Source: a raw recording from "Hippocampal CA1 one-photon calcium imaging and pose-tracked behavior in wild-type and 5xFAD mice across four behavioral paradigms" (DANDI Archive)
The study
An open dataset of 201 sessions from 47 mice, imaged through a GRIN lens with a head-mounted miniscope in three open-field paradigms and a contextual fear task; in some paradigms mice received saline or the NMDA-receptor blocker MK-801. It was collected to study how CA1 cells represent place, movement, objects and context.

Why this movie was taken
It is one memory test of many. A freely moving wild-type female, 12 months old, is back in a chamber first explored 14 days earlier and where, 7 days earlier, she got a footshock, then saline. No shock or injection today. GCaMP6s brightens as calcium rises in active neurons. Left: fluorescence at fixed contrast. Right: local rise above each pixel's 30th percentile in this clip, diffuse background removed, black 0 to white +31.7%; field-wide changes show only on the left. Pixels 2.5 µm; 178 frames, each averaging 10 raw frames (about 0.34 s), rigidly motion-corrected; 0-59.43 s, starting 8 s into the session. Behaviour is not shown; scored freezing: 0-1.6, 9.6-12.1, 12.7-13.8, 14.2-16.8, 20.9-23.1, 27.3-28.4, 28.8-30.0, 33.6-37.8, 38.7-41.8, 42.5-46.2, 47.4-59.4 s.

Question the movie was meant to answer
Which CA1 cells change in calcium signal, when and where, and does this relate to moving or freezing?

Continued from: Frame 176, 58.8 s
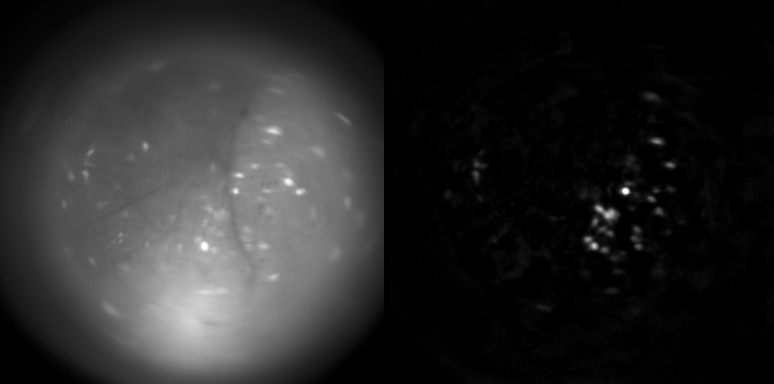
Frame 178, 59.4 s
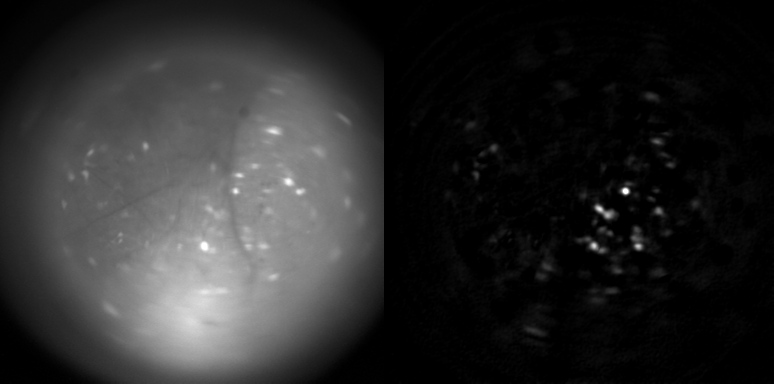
CA1's second joint wave peaks in the cluster around 59.1 s and begins to narrow there, although the population signal is still rising. In the upper cluster beside the vessel, the smaller member brightens while its broader companion holds, then eases by 59.4 s. Just beyond the vessel, the nearest row's lowest body strengthens by 59.1 s and stays lit, but cells farther out fade. The raw glow of the whole field is about 12% above its level at 58.1 s and climbing, an increase like those around earlier freeze endings; the clip stops here, so whether she then moves is unknown.

Far from the vessel, the branching cell dims as a separate neighbouring body appears at 59.4 s. Faint streaks emerge near the edge glow in the same frame, so slight tissue shift may explain these weaker changes. The small cell near the vessel stays bright.

Across the clip, single cells fire during both scored states, and several repeat in each, so no cell followed here simply marks movement or freezing. The population does lean: local calcium rises start about twice as often outside scored freezing, and the field-wide glow falls in the longer freezes and recovers around their ends, with exceptions such as this wave.

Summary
CA1 pyramidal cells combine CA3 and entorhinal input under local inhibition; GCaMP6s reports their bursts as a fast calcium rise and slower fade. Here two signals ran together. The glow of the whole field, from neuropil and out-of-focus cells, climbed about 25% as the mouse left the first freeze, fell 13-16% within about 2-3 s of the freezes starting at 9.6, 20.9 and 33.6 s, and recovered around freeze endings. Within it, small, changing sets of cells fired. The branching cell far from the vessel filled its soma and dendrites within about a frame near 2.0 s and flared again near 9.4, 14.8, 32.6 and 45.0 s, more weakly near 38 s; its fine processes cleared before its soma. Cells beside and beyond the vessel were recruited cumulatively from 18 to 21 s and widely from 30 to 34 s. Later the cluster beside the vessel fired in repeated bouts, each with a field-wide rise. Within the final freeze, bouts at 51.7-52.0 and 58.4-59.4 s flanked near-silence at 54.4 s.

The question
Largely yes for the population, only partly for single cells. The field-wide signal followed the video motion score (correlation of 2 s means 0.76; 0.60 without slow trends, above every time-shifted comparison), and local calcium rises began about twice as often outside scored freezing. Single cells did not sort into moving and freezing types: the branching cell, the forked pair and the cluster fired in both. Rises at 11.1, 45.0, 51.7, 55.4 and 58.4-58.8 s came well into freezing, so lag from earlier locomotion cannot explain them, though small movements or arousal could. The link is only a correlation in one minute: focus and blood volume also alter the glow, position is not shown, and three other mice in memory tests (two given saline, one MK-801) showed a weaker relation that did not exceed shifted comparisons.

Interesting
1. Bright bodies and beaded processes far from the vessel faded smoothly, the largest with a time constant near 18 s, while other cells brightened. Bleaching of the whole field is far too small to explain this. Sustained firing winding down after she entered the chamber, or slow calcium clearance, are likelier; focus may contribute. Moderate confidence. Test with longer sessions and a calcium-insensitive reference fluorophore.

2. The cluster's bouts inside freezing were not purely local: after 35 s the cluster and the glow far from it rose and fell together (correlation about 0.8). Arousal shifts or small movements within immobility, which recruit CA1 place cells in other work (PMC13400744), or ripple-related input could drive them. In another session this mouse's glow varied as much while she hardly moved, so locomotion is not required. Confident of the coactivation, not of its cause. Test with raw-rate imaging, field recordings and whisker or pupil tracking.

3. One small cell near the vessel stayed lit from about 38 s to the end, while its companion faded by about 54 s. This could be sustained firing, slow calcium clearance or an interneuron. The persistence is clear, its cause uncertain. Test with faster indicators, voltage imaging and cell-type labels.

